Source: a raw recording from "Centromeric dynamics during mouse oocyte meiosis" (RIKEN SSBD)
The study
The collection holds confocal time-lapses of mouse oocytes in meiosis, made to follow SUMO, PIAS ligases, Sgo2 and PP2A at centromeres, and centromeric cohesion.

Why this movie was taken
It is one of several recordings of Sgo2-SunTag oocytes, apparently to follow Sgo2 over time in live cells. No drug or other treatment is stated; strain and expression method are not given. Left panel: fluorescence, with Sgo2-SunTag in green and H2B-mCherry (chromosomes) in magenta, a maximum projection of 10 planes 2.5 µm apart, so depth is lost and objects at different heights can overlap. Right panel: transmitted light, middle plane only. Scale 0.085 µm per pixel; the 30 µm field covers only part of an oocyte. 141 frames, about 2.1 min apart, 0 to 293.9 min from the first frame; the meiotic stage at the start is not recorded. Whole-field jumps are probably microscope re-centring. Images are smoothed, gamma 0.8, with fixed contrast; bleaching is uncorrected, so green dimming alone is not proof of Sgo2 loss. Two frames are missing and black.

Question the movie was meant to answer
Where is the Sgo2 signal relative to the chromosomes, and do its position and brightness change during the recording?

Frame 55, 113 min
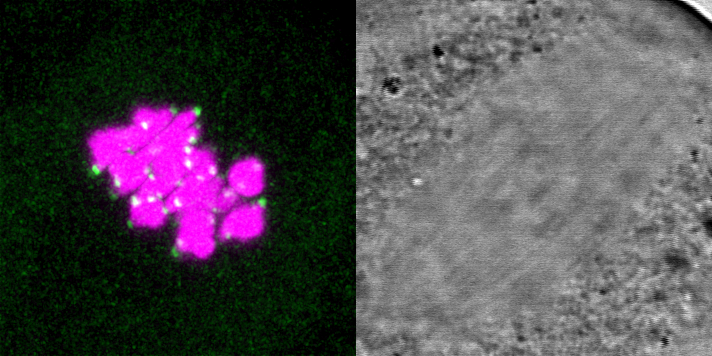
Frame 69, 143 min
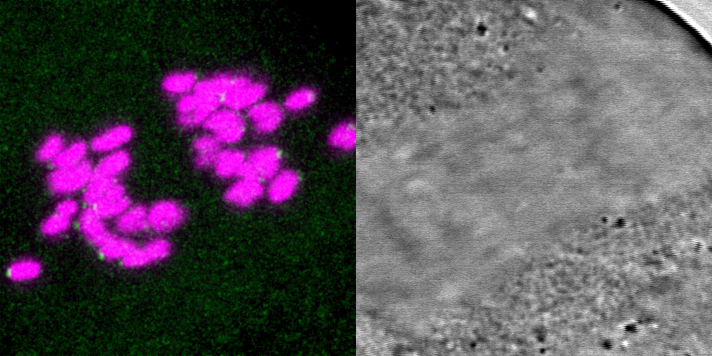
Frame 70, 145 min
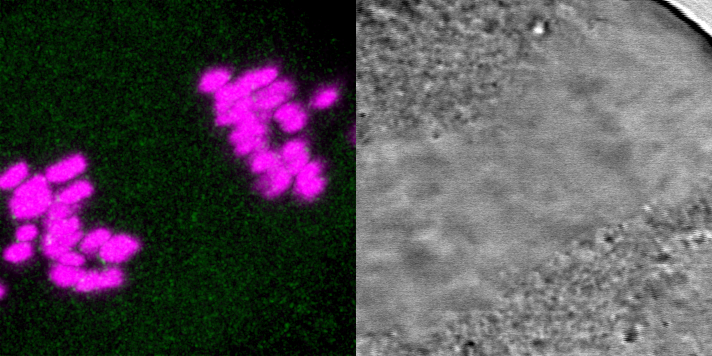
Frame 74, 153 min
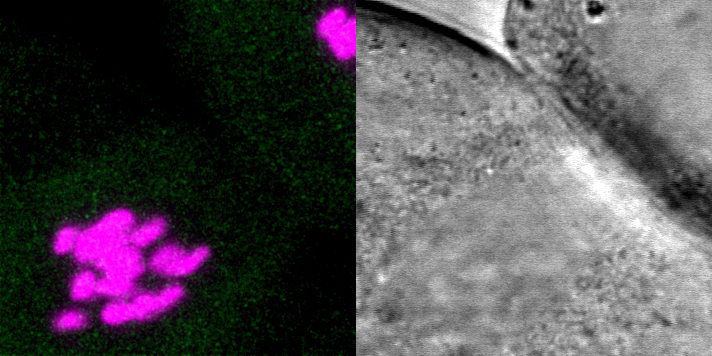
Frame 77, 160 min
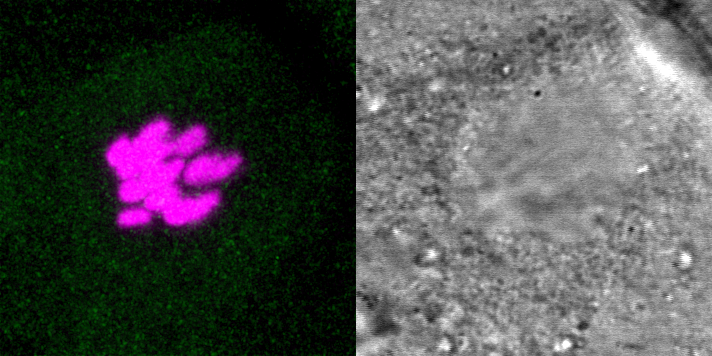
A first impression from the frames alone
Early-separating chromosomes seem to keep Sgo2 until it falls across the whole set. Seen: single bodies leave the band at 134-136 min. At least one outlier on each side carries Sgo2 at its poleward tip, and the farthest inner one still shows a tip focus at 143 min, when most foci in the main sets have already faded. All are nearly gone by 145-149 min. Inference: if the leaders are separated homologs, neither separation nor loss of inter-homolog tension displaces Sgo2 immediately. A cell-wide change, such as falling Cdk1 or Aurora activity or APC/C-driven degradation, would fit better. The leaders act as an internal control for local versus global removal. The 134 min inner leader shows no clear focus, so depth or real variation between leaders remains open.

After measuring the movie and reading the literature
One early-leaving chromosome keeps its cohesion protector
In one dividing mouse egg, one of four chromosomes that set off before the rest clearly still carried a bright spot of the protector protein Sgo2 minutes later, so leaving early need not strip the protein at once, but the other early chromosomes were dimmer or unclear and the cause is untested.

Shugoshin-2 guards sister-chromatid cohesion through the first meiotic division. It sits at centromeres in metaphase I, fades around anaphase I and returns before metaphase II. The question was whether chromosomes that leave early lose it early.

The test that would settle this, aligning each leader's decay to its own separation or to bulk anaphase, cannot be run. The clearest leader leaves the field before it fades, and raw stacks are not available. What can be counted is retention, and the count is modest: of five early-leaving bodies, four in L6 and one in L10, one keeps a bright focus, one keeps a fading focus, and three are marginal or dark.

The bright one is the inner leader of L6. It starts to leave at frame 64 and its tip measures 140, then 32 and 44, then 137, 84 and 115. At frame 69 it is the brightest focus in the field, while the top twenty foci average 59. Chromosome-free windows give about 16. So in this chromosome departure did not strip Sgo2 within 6-10 min. The first cortical leader falls with the bulk after a gap (84, 50, 58). The second cortical leader is at 45 by frame 67 against 97, the second inner one at 34 against 70, and the L10 body at 24 against 71. These speak against general retention. Most have dimmer H2B, suggesting defocus between planes 2.5 µm apart, but the second inner leader does not.

The projection can delete or weaken foci: a joined bivalent in L10 varies from 41 to 135. It could overlay an unrelated focus, but that would have to follow one isolated leading tip for three frames. H2B is saturated, and display smoothing and gamma make values relative.

Bulk foci reach half within 0.4 frame of bulk splitting in three of three readable oocytes. That looks like a shared clock, but the bulk also separates together, so it cannot separate the models. A fall before splitting is seen convincingly in one frame of L10 only. Bleaching is excluded as the cause of the overall loss, since foci return.

I favour a mainly shared trigger at about 0.55, an own clock at 0.25, and sampling noise at 0.15. That leading bodies are separated homologs is inferred. APC/C, Cdk1, Aurora and tension were not measured.

The nearest paper opened, PMC12017502, shows a live SGO2 reporter destroyed through APC/C motifs in anaphase I, at whole-oocyte level. PMC12436617 states the displacement and return. The probable source, Ding et al. 2018, could not be read. What remains new is one chromosome in one oocyte.

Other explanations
Each chromosome has its own clock, set by its own separation or tension loss. For: R2 (45 against bulk 97 at f67), L2 (34 against 70 at f68) and the L10 body (24 against 71 at f37) are low just after detaching; R1 is falling by f67-68. Against: L1 at 137 at f67 and rank 1 at f69. A lag of about 10 min would still fit L1. About 0.25.

Depth and sampling noise, or max projection, decide which leaders look bright, and no biology can be read from them. For: H2B dimming in most gaps, 3-fold scatter in a control bivalent. Against: L1 in three consecutive frames at its leading tip. Likely for many gaps; about 0.15 that nothing remains.

Leaders are precociously separated or abnormal chromosomes: untestable here, about 0.05.

Bleaching as cause of the overall fall: rejected, as foci are stable for about 65 frames, collapse in about five and return.

Degradation versus dispersal: not separable. Diffuse green is flat through f60-71, and a free SunTag antibody pool may dominate it.

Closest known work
Nearest: PMC12017502 (opened). A live SGO2 reporter in mouse oocytes is destroyed late in meiosis I, about 30 min before polar body extrusion, through APC/C motifs (KEN, D-box). Same: timed loss around anaphase I. Differs: whole-oocyte level, no single centromeres, no leaders. Left as new: one leading chromosome with retained focus.

PMC12436617 (opened): most endogenous Sgo2 is displaced from pericentromeres at meiosis I exit and returns by metaphase II; no leaders.

PMC8013787 (opened): deprotection at meiosis II needs APC/C, not tension; Sgol2 persists around kinetochores as sisters separate at anaphase II onset. Similar logic, different division.

PMC8629431 (opened): in oocytes, SGOL2 is reported just proximal to co-oriented kinetochores from MI to TI, which differs from the near-complete loss of signal here; no per-chromosome timing.

PMC3969274 (opened): falling Cdk1 stops checkpoint reactivation when tension is lost; a global switch, not Sgo2 loss.

PMC4066400 (abstract only): yeast Sgo1 leaves reversibly under tension, a local rule.

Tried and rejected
Loss before separation as proof of a cell-wide clock: with proper baselines it rests on one frame in one of four oocytes; withdrawn as main evidence. My first version overstated L10 as falling two to three frames early and left out the L10 leader.
Poleward position against brightness in L6, L10, L3: no consistent trend; one isolated metaphase frame (L10 f33, rho 0.53) shows the level of chance results.
Leader L2: not trackable while a neighbour is close; only its isolated frame f68 (34, against the reading) is used.
Diffuse green as degradation readout: flat and uninformative.
Automatic tip picks for R2 at f65-66 hit a neighbour and were replaced by hand boxes.
L25: too noisy and oblique for leaders or spread.

